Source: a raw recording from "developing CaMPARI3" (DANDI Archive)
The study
CaMPARI is a fluorescent calcium sensor that violet light converts permanently from green to red while calcium is high. Its fluorescence also dims reversibly on binding calcium, the opposite sign to GCaMP. To develop CaMPARI3, the authors expressed CaMPARI1 and candidate variants in mice and compared them by two-photon imaging of the living visual cortex.

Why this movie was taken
It is one of many recordings made to compare variants. Living mouse phpV18-2 (P60, sex not recorded) expresses CaMPARI1 variant 18 after retro-orbital injection of a PHP.N-capsid virus. Imaging at 950 nm, 170 µm deep by the recording's name, during visual stimulation whose type and timing are not stored. Left: fluorescence (active neurons get darker). Right: same area, fall below each pixel's 85th percentile in the clip, in noise units (1 black, 12 white); a calcium rise would look white, but noise mottle, movement, bleaching, stray light or vessel shadows can also show. The clip covers 0 to 59.6 s: 150 frames, 0.4 s apart, each averaging 12 raw frames, smoothed in time and space. It is a 172 x 172 px crop of a 512 x 512 field, enlarged 2-fold, placed using the authors' traces, not at random. No motion or bleaching correction stated; scale not recorded.

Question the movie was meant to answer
Does this variant's fluorescence change in cortical cells during visual stimulation, and if so where and when?

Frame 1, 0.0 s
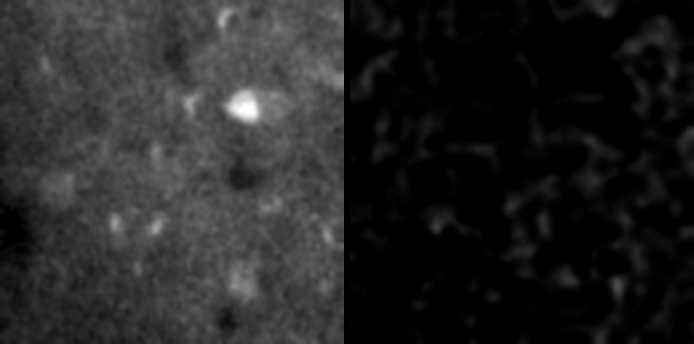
Neurons in the visual cortex of a living mouse, probably in upper layer 2/3 at this depth, carry CaMPARI1 variant 18, delivered by a virus injected into the blood. When such neurons fire, voltage-gated channels admit calcium; the sensor's calmodulin domain binds it, wraps its partner peptide and makes the green chromophore dimmer. Pumps and exchangers then clear the calcium and fluorescence recovers. Permanent conversion would also need violet light, so what is being probed here is the reversible dimming while the animal is visually stimulated.

Expression looks uneven. One compact, very bright cell body, tapering at one side as if into a process, touches a much fainter, rounder neighbour, and a few other dim, soma-sized patches sit in a diffuse glow, probably neuropil made of labelled dendrites and axons. The small bright spots may be processes cut in cross-section, or autofluorescent deposits. The dark gaps are probably vessels or unlabelled cell bodies.

At this moment no cell shows clear activity: the bright soma and its neighbour have essentially no fall below their own high-fluorescence reference, and the faint, branching mottle elsewhere follows no cell outline, as expected from noise. The cells therefore appear close to low calcium, though weak activity could be hidden.

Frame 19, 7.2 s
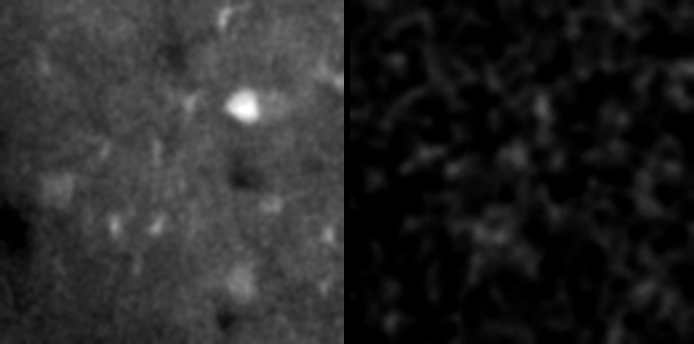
The neurons stay close to their low-calcium state for the first six seconds. The bright cell body, its faint neighbour and the dim soma-sized patches keep their fluorescence, and the weak mottle never settles on the same cell twice.

At 7.2 s a slightly stronger but still faint drop in signal spreads across much of the field, without outlining any soma. If it is calcium, it probably lies in the neuropil, where many dendrites and axons receiving shared visual or arousal-related input would each bind a little calcium to the sensor and dim together. A small shift in depth fits about as well: the small forked process beside the bright soma fades a little while a few other thin processes look clearer. Blood absorbing more light as vessels dilate could also dim broad areas. The drop is little stronger than the mottle at the start, so only persistence or growth would make it convincing.

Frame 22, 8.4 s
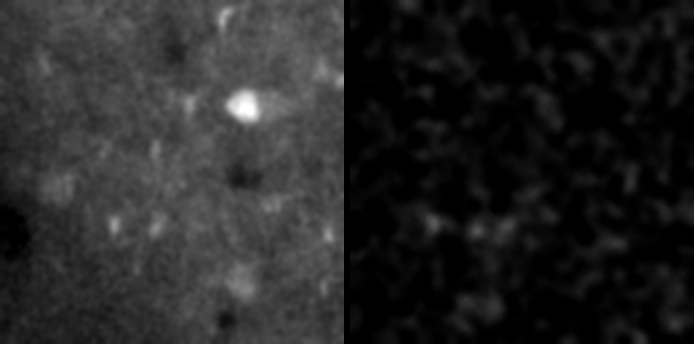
The broad drop in signal stops growing but does not yet go away. Fluorescence across the field reaches its lowest point, nearly 2% down, at 7.6 s and has recovered only slightly by 8.4 s. A brief shared input to dendrites and axons, cleared slowly by pumps and exchangers, could do this. So could dilating vessels absorbing more light, or a passing shift in depth. The tissue shows no measurable sideways movement, and the contrast of the dark gap below the bright soma stays within its usual scatter, so nothing here singles out a shift.

The strongest remaining change is a few faint, separate spots of dimming near the pair of small bright structures. The right member loses several percent of its fluorescence around 8 s, and other spots lie beside the pair or in plain neuropil. A dendrite segment taking in calcium is possible, but the spots change shape from moment to moment, and a slight depth change of a thin process fits equally well. The bright soma, its neighbour and the larger dim somata show no clear drop, so there is still no convincing cellular response.

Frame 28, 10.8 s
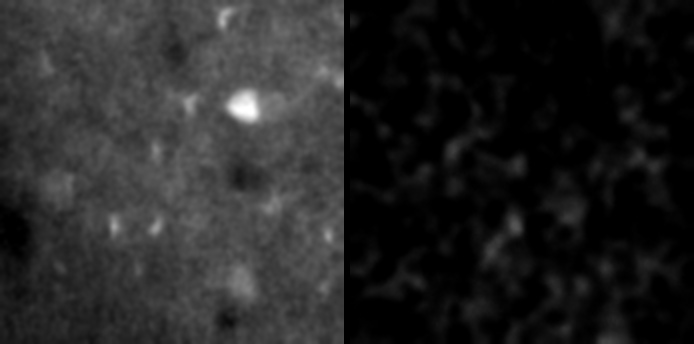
The neurons still show no clear calcium response. The bright soma, its faint neighbour and the dim soma-sized patches do not dim convincingly, and the broad fall across the neuropil continues to ease slowly. Among the weak spots near the pair of small bright structures, the one at the left member fades within about a second, while those around the right member merge beside it and then narrow into a short oblique streak.

A calcium rise in a thin dendrite or axon could make such a streak, and the dimming at the right member has now lasted over three seconds, longer than most of the mottle. However, it stays faint, keeps changing shape and lies mainly along the edge of and just below the bright structure, which itself looks narrower and more tilted. A slight change of depth therefore explains it at least as well, since the tissue as a whole does not move sideways. The forked process beside the bright soma, which had dimmed, is regaining its fluorescence over the same period, again without any soma firing.

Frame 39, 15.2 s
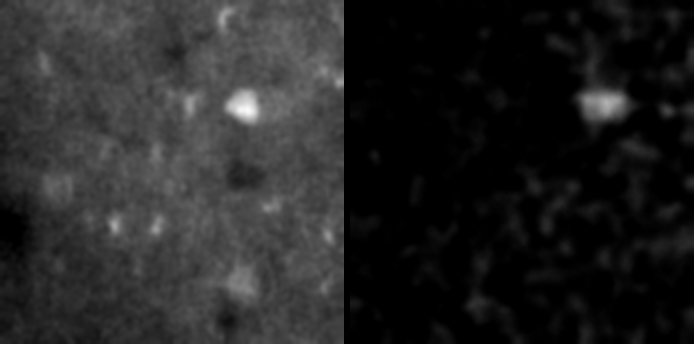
The bright neuron and its faint neighbour now show the first convincing candidate calcium response. A weak fall in fluorescence begins in the bright soma at about 14.0 s while the neighbour is still at rest. The neighbour starts to dim only from about 14.8 s. By 15.2 s the fall is far stronger than any earlier mottle and covers most of the bright soma and the adjoining neighbour, which has lost about 7% of its signal, nearly a third of its contrast against the neuropil. This fits a burst of spikes opening voltage-gated calcium channels, with the sensor dimming as calcium binds.

The two cells may share visual or arousal-related input, with the neighbour recruited about 0.8 s later. That lag also makes simple light spread from the bright soma a poor explanation, because spread light would dim both at once. A depth shift could also dim both, though the pair of small bright structures and the dark gaps stay steady and the fall fills the cells rather than tracing one edge. The link to a stimulus is unknown. The weak patch beside the right small structure fades without growing, so it still gives no convincing response.

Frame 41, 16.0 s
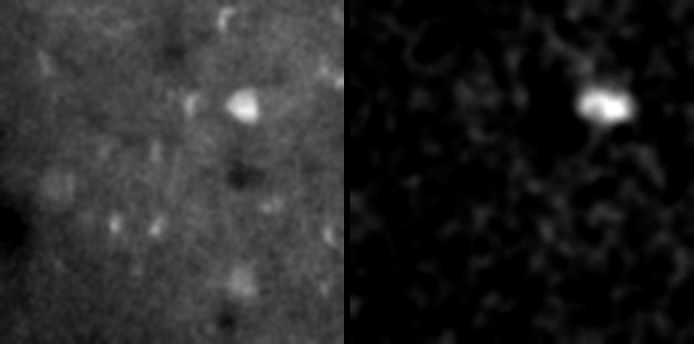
The bright neuron and its faint neighbour reach the peak of their calcium load, which strengthens the case for a real response. The bright soma's fall steepens to about 11% by 15.6 s and is already flat or easing at 16.0 s, while the neighbour, which started later, is still at its deepest, also about 11%. Influx through voltage-gated channels is probably now balanced by extrusion and buffering, with firing continuing a little longer in the neighbour.

The fall is deepest where the bright soma meets the neighbour and weaker in the bright soma's lower part. Against the surrounding neuropil the neighbour loses nearly half its contrast, against about a fifth for the bright soma, so it may be the more strongly responding cell. Sideways movement does not explain this, because the rest of the tissue stays fixed to within a small fraction of a cell's width, and the dim somata and paired small structures show no matching fall.

A faint strand lengthens below the two cells and another persists above; these could be dendrites taking in calcium, but they are scarcely stronger than the mottle. The neuropil across the field also dips by about 1%, weakly and without cell outlines. The strong response remains local to the two cells.

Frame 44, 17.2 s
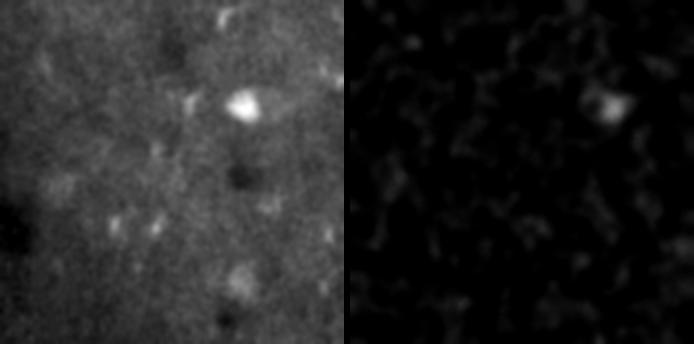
The bright neuron and its neighbour are now clearing their calcium load. In the bright soma the fall in fluorescence is already shrinking by 16.4 s, is nearly halved by 16.8 s and is down to about 4% by 17.2 s, so the 16.0 s level was close to a peak rather than a sustained plateau. Firing has probably slowed or stopped, letting pumps and exchangers outpace influx; as calcium leaves the sensor, the bright soma brightens and the neighbour re-emerges from the neuropil. This reversal rules out bleaching as the main cause.

Recovery is uneven: most of the bright soma is back near its reference, while the neighbour still holds about half of its peak dimming, strongest where the two cells meet. The neighbour peaked later and may have held more calcium or cleared it more slowly. No sideways movement accompanies this, so a displaced edge is an unlikely cause.

The faint strand below the two cells shortens and fades with the somata, mildly favouring a connected process. The other dim somata still show no matching event.

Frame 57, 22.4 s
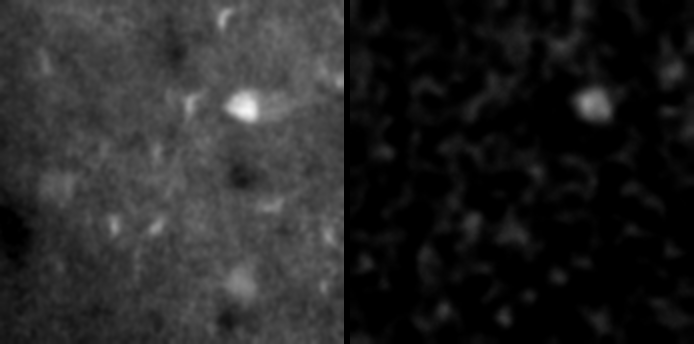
The bright neuron takes in calcium again, this time without its neighbour. The earlier load clears first: the bright soma is back at its reference by 18.8 s, within about three seconds of its peak, while the neighbour keeps a weak fall of about 4% until nearly 20 s. A faint fall returns in the bright soma from about 20.4 s, steepens through 21.2 s, reaches about 10% at 22.0 s and has started to ease by 22.4 s. This second response is almost as deep as the first. A burst of spikes probably explains it, and its gradual build-up over nearly two seconds suggests firing that accelerated rather than one sudden volley.

The neighbour stays visible and recovers fully while the bright soma dims, so the two cells can be active separately. It also shows that light from the bright soma does not noticeably darken the neighbour when that soma dims; the first event was therefore a change in both cells.

A depth shift is a weak alternative: the paired small structures dim a little, and weak mottle rises across the field at 22.4 s. However, the fall fills one soma from edge to edge and spares the cell touching it. The dim somata remain unresponsive.

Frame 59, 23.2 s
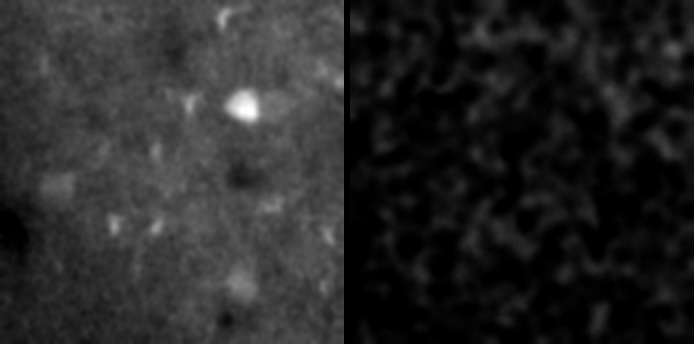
The bright neuron clears its second calcium load quickly. Its fall in fluorescence peaks at 22.0 s, is down by about a quarter at 22.4 s, more than halved by 22.8 s and close to the mottle by 23.2 s. Firing probably stopped near 22 s, and pumps and exchangers then removed the calcium in little more than a second. The bright soma had lost 4 to 5 percentage points of dimming in 0.8 s after the first event too, so this clearance is brisk but not out of character, and a slow build-up followed by a faster fall is what an accelerating burst that ends abruptly would give.

As the bright soma recovers, the neighbour begins to dim on its own, losing about 6% by 23.2 s. This is about half its earlier response and no deeper than some patches of plain neuropil, so it is only a candidate.

The neuropil across the whole field also reaches a low point, nearly 2% down, at 23.2 s. Similar weak dips came near 7.6 and 16 s, so some input or state change shared by many dendrites and axons may be returning every seven to nine seconds. Vessel or slight depth changes recurring at that interval could look the same. The other dim somata stay unresponsive.

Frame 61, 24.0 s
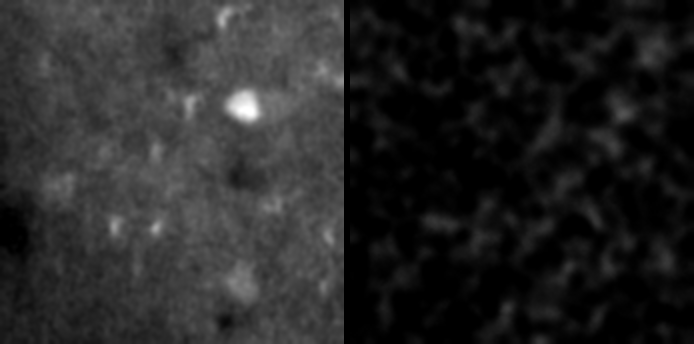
The bright neuron stays near its low-calcium state. Its soma holds most of its recovered fluorescence through 24.0 s with no fall of its own, so its second response was not followed by renewed firing.

The neighbour keeps the one weak fall worth following. It persists beside the bright soma from 23.2 s, gathers into a compact spot over the neighbour by 23.6 s and changes little by 24.0 s, at about 6% below reference. A small calcium load in that cell, from a few spikes after the bright cell has finished, could do this. However, 1 to 2% of the fall is shared with the whole field, which is still dim, and the rest is no deeper than patches that come and go in plain neuropil. Sideways movement of the bright soma's edge is unlikely, since the tissue holds its position and that soma shows no matching change; a small depth change remains possible.

A faint curved streak between the forked process and the bright soma sharpens too, but follows no clearly labelled dendrite. One dim soma looks patchier without a matching fall, which suggests noise or focus rather than calcium.

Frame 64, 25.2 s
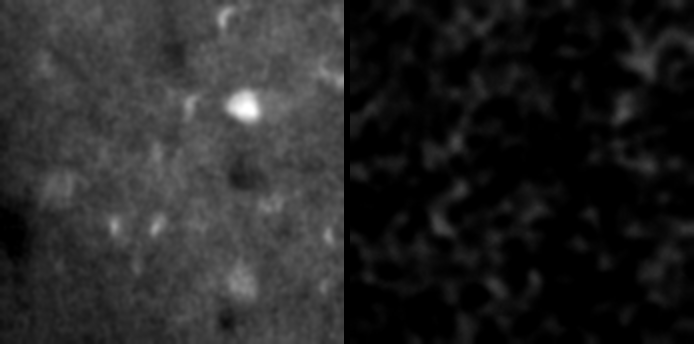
The bright neuron remains near its low-calcium state, with no renewed burst. Its soma holds its fluorescence throughout, and the dim somata still show no fall that fills a cell.

The neighbour's weak dimming has now lasted about two seconds at a nearly constant level; by 25.2 s it looks like a small upright patch beside the bright soma. A little calcium held up by sparse firing could do this, because the fall stays on the cell while the field-wide mottle eases. It remains too shallow to tell from neuropil fluctuation or a slight depth change. Displacement along the bright soma's edge is unlikely, since neither that soma nor the surrounding tissue moves sideways.

A faint branching and arching patch also strengthens above the neighbour by 25.2 s, as a thin process close by becomes more continuous. Calcium entry into fine dendrites could do this, but a focal shift seems likelier. The curved streak near the forked process fades, supporting noise rather than a dendritic response.

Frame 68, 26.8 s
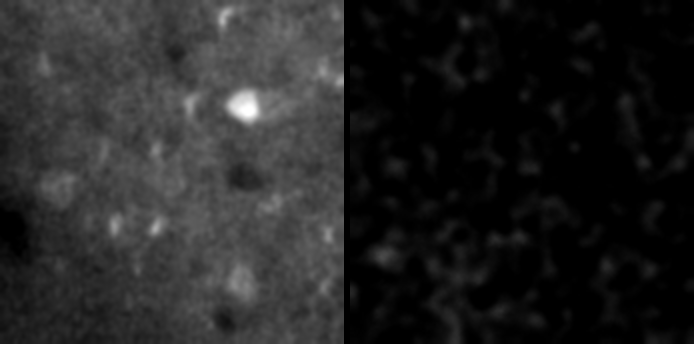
The bright neuron and its neighbour settle further toward low calcium, with no new burst. The bright soma holds its fluorescence throughout. The neighbour's weak dimming persists to 26.0 s, fades at 26.4 s and is only a thin trace by 26.8 s, while the cell's faint fan-shaped outline becomes clearer beside the bright soma. Slow clearance of a small calcium load could do this, but so could the neighbour returning to focus.

The branching patch above it weakens by 26.0 s, and the dimming beside the left small structure breaks up over the same period, so neither supports a sustained dendritic response.

A faint spot instead strengthens by 26.8 s in neuropil close to the dark gap at the field edge, which probably is a vessel and now looks slightly broader. Vessel widening or tissue shift is likelier than local calcium entry there, since no labelled soma is outlined. The dim somata remain unresponsive.

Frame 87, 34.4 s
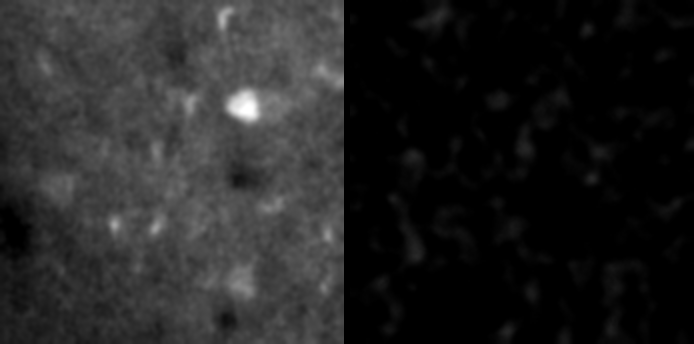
The neurons pass through another quiet period, and neither the bright soma nor its neighbour repeats its earlier strong responses. The bright soma holds its fluorescence within about 2 to 3%, and the neighbour's fan-shaped outline stays visible beside it. The lower dim soma dims by about 4% across much of its outline near 32.8 s and recovers by 34.4 s, but patches of plain neuropil fluctuate as much, so this is not a convincing response.

The neuropil across the field dips again, by about 1%, near 32 s and recovers by 34 s. Dips of this kind have now come near 7.6, 16, 23.5 and 32 s, roughly every eight seconds. A shared, recurring input that puts a little calcium into many dendrites and axons would fit, as would a recurring vessel or depth change.

The one change that stays put is in a thin labelled process above the left small structure. It fades into the neuropil by 29.2 s with a compact drop in signal, remains faint at 30.4 s, and is still weakly reduced at 32.0 s before partly re-emerging at 33.2 s. Calcium entry into a dendrite could last this long, but a process this thin also fades when it slips slightly out of focus, and no soma responds with it.

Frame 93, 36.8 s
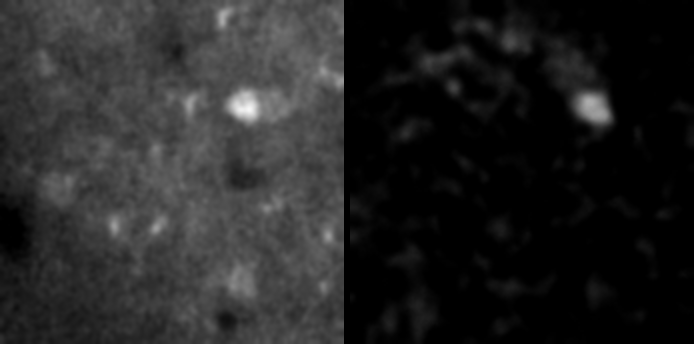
The bright neuron takes in calcium again, and this time the response is confined to it and the neuropil nearby. It rests until about 35.2 s, a trace of dimming appears at 35.6 s, and the fall in fluorescence is clear across the soma at 36.0 s, nearly doubling to about 9% by 36.8 s. A new burst of spikes probably opens voltage-gated channels faster than pumps can clear the calcium.

The neighbour keeps its outline and shows no matching fall, so once more the two cells fire separately and light from the bright soma does not spread enough to dim the neighbour. The dark gap below the soma broadens and blurs, so a slight focal shift may contribute, but the steady neighbour and forked process argue against movement as the main cause.

A weaker, patchy fall spreads through neuropil above and beyond the soma by 36.8 s, about 2% deeper than the rest of the field. Calcium in dendrites and axons, some perhaps belonging to this cell, could cause it, but so could focus or vessel changes. The dim somata remain unresponsive.

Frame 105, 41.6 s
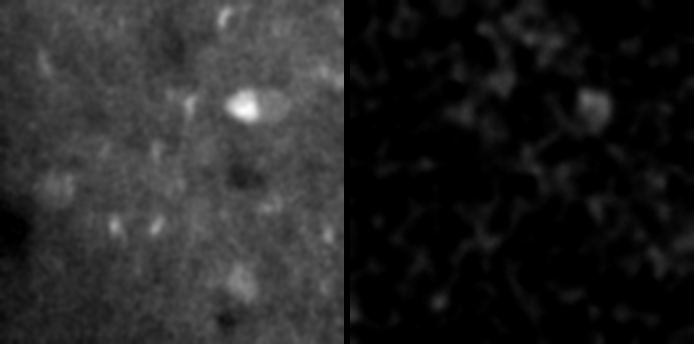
The bright neuron loads more calcium, then clears about half of it, making this its strongest response so far. Its soma keeps dimming past 36.8 s to a maximum of nearly 14% at 38.0 to 38.4 s, more than two seconds after onset. Sustained firing probably kept voltage-gated channels supplying calcium.

Recovery begins by 39.2 s and is steep up to 40.0 s, then nearly stalls: from 40.0 to 41.6 s the soma stays 6 to 7% dim, close to half the peak. Pumps and exchangers probably removed the first half quickly. The shoulder could be continued firing at a lower rate, slow final clearance or slow calcium release from the sensor; other work reports slow calcium unbinding for the parent CaMPARI1 (PMC6202339). Because this cell cleared its earlier loads without such a stall, continued firing is the likeliest.

The neighbour keeps its outline without a matching fall, and the forked process stays put, so movement is unlikely to be the main cause. A faint patch above the soma deepens around 38.8 s and fades as the soma recovers. It lies as far from the soma as the unresponsive neighbour, so it is not simply spread light; it could be a dendrite of this cell or nearby neuropil. Other neuropil spots shift and vanish, and the dim somata stay unresponsive.

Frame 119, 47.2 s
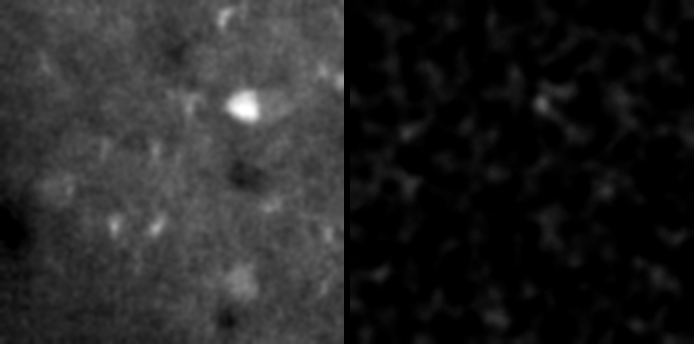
The bright neuron finishes clearing its calcium and returns to rest, abruptly. Its soma is still about 5% dim at 42.0 s, only 2% at 42.4 s and back at its reference by 42.8 s. The sensor and the pumps can therefore release and remove this much calcium within about 0.8 s, so the shoulder before it probably reflects firing that continued until about 42 s and then stopped, rather than slow clearance. Recovery from the peak near 38.4 s takes a little over four seconds, against about three after the first event. The soma shows no new fall through 47.2 s.

The forked process beside the soma dims weakly from 45.2 s, with a compact spot strong at 47.2 s. Local calcium entry into a dendrite is possible, but the process also blurs and spreads while the neighbour changes from round to faint and drawn out, so a slight focal shift is likelier. The neuropil across the field also dips by about 1% near 47 s, and the neighbour and one dim soma lose about 4% with it; none of these falls exceeds the fluctuation of plain neuropil, so no further cell is clearly active.

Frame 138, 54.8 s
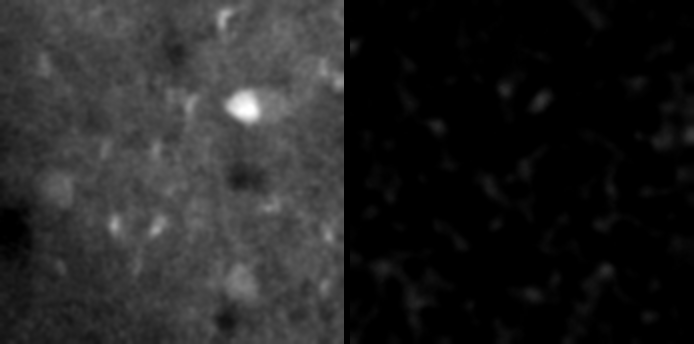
The neurons stay at rest, and the bright soma takes in no measurable new calcium for more than ten seconds after clearing its last burst. It holds its fluorescence throughout, the neighbour stays beside it with no lasting fall filling its outline, and the dim somata remain unresponsive. Mottle across the neuropil also subsides, becoming sparse by 53.6 s, so at that moment there is no sign of shared input loading its dendrites and axons. That near-complete return to reference this late in the clip also argues against substantial bleaching.

The forked process is the only place where weak dimming keeps recurring. The spot seen at 47.2 s weakens by 51.2 s but is still there at 54.8 s, about ten seconds after it first appeared. Slow calcium clearance in a dendrite is possible, but every somatic response cleared within about five seconds of its peak. The spot also changes shape as the fork becomes more like a single tilted strand, while another thin process, above the left small structure, now stays brighter than it was early on. A slight, lasting shift in depth is therefore likelier.

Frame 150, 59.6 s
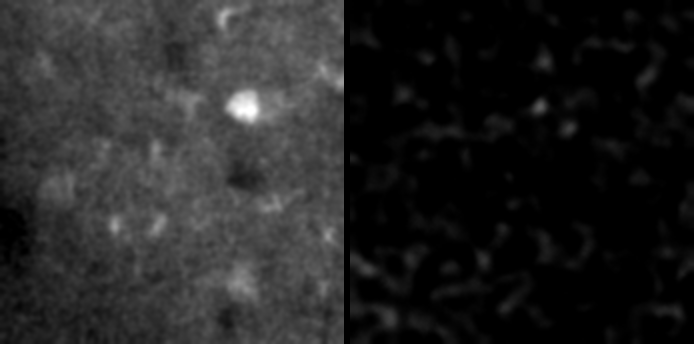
The bright neuron stays essentially at low calcium to the end of the clip. A weak fall of about 4% fits its soma at 55.2 to 56.0 s, then fades from 56.4 s, leaving only patchy traces. A few spikes could do this, but the fall is scarcely stronger than the mottle and far weaker than the bursts near 16, 22 and 38 s. The whole field loses over 1% at the same moment, about eight seconds after its previous dip, and the lower dim soma dims by a similar 4 to 5%, no more than plain neuropil can. The neighbour remains visible without a fall filling it.

The forked process keeps its weak dimming to 59.6 s, more than fourteen seconds after onset, while its outline softens. Such persistence, without somatic activity, further favours a lasting focal shift over calcium in a dendrite. New spots above and below it by 59.6 s follow no clear process.

This variant therefore appears to dim reversibly with calcium in the bright neuron, clearly three times, with its neighbour joining the first event. Without stimulus timing, none of these responses can be called visually driven.

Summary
Cortical neurons carry CaMPARI1 variant 18, which dims when firing admits calcium and recovers as pumps and exchangers remove it. Most of the minute is quiet. One bright neuron produces three convincing calcium-like events. In the first, dimming starts near 14.0 s, reaches about 11% at 15.6 s and clears by about 18.8 s; its faint neighbour follows about 0.8 s later, also loses about 11%, and keeps a weak remainder until nearly 20 s. In the second, the bright soma alone dims from about 20.4 s, reaches about 10% at 22.0 s and is almost clear by 23.2 s. In the third, again without the neighbour, dimming starts at 35.6 s, reaches nearly 14% near 38.2 s, pauses at about half that from 40 to 42 s and ends abruptly by 42.8 s. Bursts of spikes probably caused all three, though firing was not recorded.

The neighbour's weak dimming from 23 to 27 s is only a candidate. The dim somata never show a fall deeper than plain neuropil can. Neuropil near the bright soma dims weakly during the third event, and the whole field dips by 1 to 2% roughly every eight seconds. The forked process's dimming from 45.2 s to the end probably reflects a lasting shift in depth.

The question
Yes for the change, only partly for its cause. Fluorescence falls and recovers in at least one cortical cell: the bright soma dims at 14.0 to 17.6 s, 20.4 to 23.2 s and 35.6 to 42.4 s, with 15.6, 22.0 and 38.4 s showing it best. The neighbour responds clearly in the first event only. Recovery argues against bleaching, the tissue does not move measurably sideways, and steady structures nearby argue against a depth shift as the main cause. At 0.0, 34.4 and 59.6 s no soma shows a convincing response.

Whether vision drove these events cannot be judged, because stimulus type and timing are missing; spontaneous or arousal-related firing would look the same. The eight-second field rhythm is suggestive, since a recording of the same variant in another mouse shows cells and neuropil dimming strongly at that same interval. One responsive cell cannot rank this variant against others.

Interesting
1. The touching cells dim together near 16 s, but only the bright one dims near 22 and 38 s. They may share some inputs yet differ in tuning or threshold. Light spread is unlikely, because the neighbour does not dim when the bright soma dims as much or more. Confidence is moderate to high that the neighbour's own signal changed, low on why. Repeated, timed stimuli with volumetric imaging would test tuning.

2. The whole field dims weakly near 7.6, 16, 23.5, 32, 47 and 56 s, with a weaker, drawn-out dip near 39 to 42 s. Shared stimulus-driven input to dendrites and axons may cause it; vessel changes or stimulus-evoked movement could too. The rhythm is stronger than chance fluctuation would usually give, but confidence in its cause is low to moderate. Stored stimulus times and a calcium-insensitive label would decide.

3. The third event stalls halfway through its decay, then ends within about 0.8 s. Firing that continued at a lower rate and then stopped explains this better than slow clearance or slow sensor unbinding, which should not end so suddenly. Confidence is moderate from one event. Simultaneous cell-attached recording would test it.

4. Only the brightest cell responds repeatedly. Strong expression may make dimming detectable, the dim cells may be silent, or heavy expression may signal altered physiology. Confidence in any one explanation is low. A red calcium indicator in the same cells, compared across expression levels, could distinguish them.

